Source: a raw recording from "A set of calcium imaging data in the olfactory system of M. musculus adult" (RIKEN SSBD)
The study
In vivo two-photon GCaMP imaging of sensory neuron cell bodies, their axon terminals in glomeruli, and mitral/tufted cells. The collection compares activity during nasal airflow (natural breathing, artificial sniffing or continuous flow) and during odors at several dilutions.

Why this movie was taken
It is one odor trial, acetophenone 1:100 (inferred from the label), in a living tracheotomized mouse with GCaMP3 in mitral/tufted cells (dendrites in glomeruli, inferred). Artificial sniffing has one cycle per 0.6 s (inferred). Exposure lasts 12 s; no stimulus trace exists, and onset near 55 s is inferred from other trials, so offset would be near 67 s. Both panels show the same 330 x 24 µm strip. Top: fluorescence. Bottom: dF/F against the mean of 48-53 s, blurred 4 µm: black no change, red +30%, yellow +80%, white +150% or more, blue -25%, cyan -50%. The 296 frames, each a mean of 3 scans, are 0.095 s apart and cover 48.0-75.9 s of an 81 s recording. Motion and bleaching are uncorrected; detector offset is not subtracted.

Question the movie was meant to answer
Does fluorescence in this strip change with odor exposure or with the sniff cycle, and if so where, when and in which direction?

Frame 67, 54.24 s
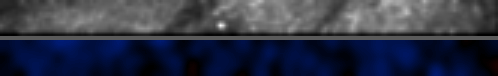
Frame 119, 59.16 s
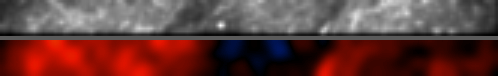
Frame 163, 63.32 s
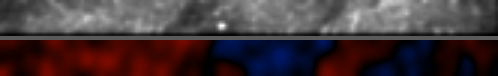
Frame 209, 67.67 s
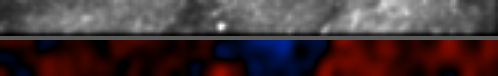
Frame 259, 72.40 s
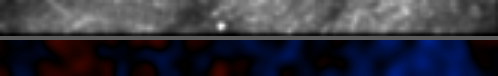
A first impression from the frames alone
Odor shifts sniff phase in opposite directions in neighbouring glomerular territories. Seen (per-frame measurements in the notes): before odor the middle trails the far territory by about 0.08 s. Under odor that lag shrinks to about 0.01 s, while the first territory's lag grows from about 0.05 to 0.15 s; both move back afterwards. The sheets agree: at 57.55 s the far and middle are raised while the first is modest, and at 59.16 s the first is still high while the other two have fallen. Inference: the odor changes when each glomerulus is active within a sniff, not only how strongly. The middle advances while its swing shrinks, which fits inhibition trimming late input better than stronger drive. Light spilling from the neighbours should add their timing to the middle, so part of the near-synchrony with the far territory could be contamination.

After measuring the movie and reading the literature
Odor shifts sniff timing differently in neighbouring glomeruli
In 4 of 4 recordings of one spot in one mouse's olfactory bulb, acetophenone made one patch of output-cell dendrites peak about 25-60 ms earlier in each artificial sniff and a neighbouring patch peak later, and both largely returned afterwards.

What could not be tested comes first. There are no blank-air or sensory-axon trials and no airflow trace, so the cause and cellular origin of this effect stay open. The count is 4 trials of one field and one odor.

Artificial sniffing at one cycle per 0.6 s drives an oscillation in three mitral/tufted territories before odor. In the main movie the far territory leads, the first follows about 45 ms later and the middle about 75 ms later. During odor the middle's lag behind far falls from 74 to 8 and 2 ms, then returns to 65 ms. The first territory's lag grows from 44 to 145 and 108 ms, then returns to 56 ms. The other three trials change in the same directions.

Against a drift-corrected 0.6 s clock, the middle is earlier in 8 of 8 odor windows (26-61 ms) and the first territory is later in 7 of 8; late odor in movie 22 includes zero. The far territory is itself delayed in 3 of 8 windows, so it contributes part of the relative change. Half splits of non-odor periods do not reproduce the middle-far or early first-far values, but one late first-far value lies inside that range.

Processing is an unlikely source. Constant-phase rhythms added to the real slow traces came back unshifted after the same averaging and filtering, and other detrending gave the same result. Motion is sub-pixel. Light spill would need a quarter to a half of the far signal, far above what the left gap shows. However, the right boundary is gradual, and gap subtraction weakens the late effect in movie 25.

The first reader's mechanism, trimming of late input, is disfavoured but not excluded. In late odor the middle's rise moves earlier by 55-62 ms in 3 of 4 trials, which trimming does not predict. Movie 25 moves 12 ms at the rise and 38 ms at the fall, which fits trimming within error. Swing falls slightly in 3 of 4 trials and rises in one. My preferred reading, an inference, is that odor input with its own latency in each glomerulus adds to the airflow rhythm. Timing is not just brightness: the middle is early in late odor at a mean within -4 to +3% of baseline (4 of 4), and the first territory differs in timing at matched brightness in both trials that allow the comparison.

Little of this is likely to be new. The probable source, Iwata and colleagues 2017, has odor phase coding in its title and, from memory, as its main claim; I could not open it. The nearest paper opened reports an odor-evoked phase advance in putative mitral cells. Beyond that paper, what remains is the opposite shifts of adjacent territories at this one site.

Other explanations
1. Inhibition trimming late input in the middle (first reader). Predicts a fixed rise, earlier fall and smaller swing. In late odor, rise/fall shifts are -62/-43, -55/-69, -55/-46 and -12/-38 ms (sd 11-20). The rise moves clearly in 3 of 4 trials, against trimming. Movie 25 (-12/-38; early -11/-37) looks like trimming, within error, though its post fall is also early (-32). Swing late against pre falls in 3 of 4 (0.159 to 0.130, 0.159 to 0.141, 0.155 to 0.140) and rises in movie 22 (0.152 to 0.160); it is also lower in post in 3 of 4. The middle's mean falls below baseline after odor in 4 of 4, so inhibition as one component is open. Trimming as the whole cause: about 15%.

2. Light spill from far. Copying the shift with far light alone needs 0.25-0.54 of the far signal and a 40-97% loss of the middle's own signal; adding the first territory gives unphysical solutions. The left gap oscillates at 0.003-0.009 against 0.033-0.067 in far. Subtracting the full gap signal leaves 87/22/-9/78, 80/23/14/69, 62/28/2/69 and 43/6/27/60 ms. Against: in movie 25 this shrinks the pre-to-late change to 16 ms, and the right boundary is gradual. Main cause: about 6%.

3. Indicator nonlinearity or slow decay. It could add to the first territory's delay (about 10%); it does not predict the middle's advance, and far brightens similarly with at most 28 ms delay. No kinetic model was run.

4. Motion, averaging, detrending or display: about 2%.

5. Changed airflow rhythm at the odor switch. A shared change would move all territories together, which is not seen. A mechanical change acting differently on each glomerulus cannot be excluded without blanks: about 5%.

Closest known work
- PMC7378796 (opened), nearest paper opened: in excitatory odor responses of anesthetized mice, putative mitral cells fire earlier in the sniff (268.6 to 206.7 ms) while putative tufted cells keep their timing. Same: odor shifts sniff phase. Differs: single-cell electrophysiology, advance graded with rate. Left beyond it: opposite shifts in adjacent territories, and an advance at near-baseline mean fluorescence.
- Iwata et al. 2017, Neuron (not found in PMC, not opened; title from a check, content from memory): probably the same data, with odor phase shifts as a central claim. Probably leaves little new.
- PMC8059884 (passages read): glomerulus- and odorant-specific input latencies, with matching ranges for glutamate signals and sensory terminals. Not the same measurement.
- PMC12236928 (passages read): glomerular latency ranks swap between odors; awake mice, onset latency.
- PMC3610170 (passages read): M/T glomerular imaging and sniff timing; no such shift in the passages seen.

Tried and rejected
- Gap subtraction (x 0.5, 0.7, 1): the advance in middle-far lag survives in 4 of 4, weakly in movie 25 late.
- Subtracting 10-30% of far: survives.
- Two-source leak: unphysical or too large.
- Motion: sub-pixel.
- Filter, gamma and frame-averaging artefact: constant-phase injection returns no shift in 4 of 4. The original 28 Hz scans could not be reanalysed.
- Shrinking swing: inconsistent.
- Trimming as sole cause: disfavoured in 3 of 4, not in movie 25.
- Not possible: blanks, dilutions, sensory axons, airflow trace.

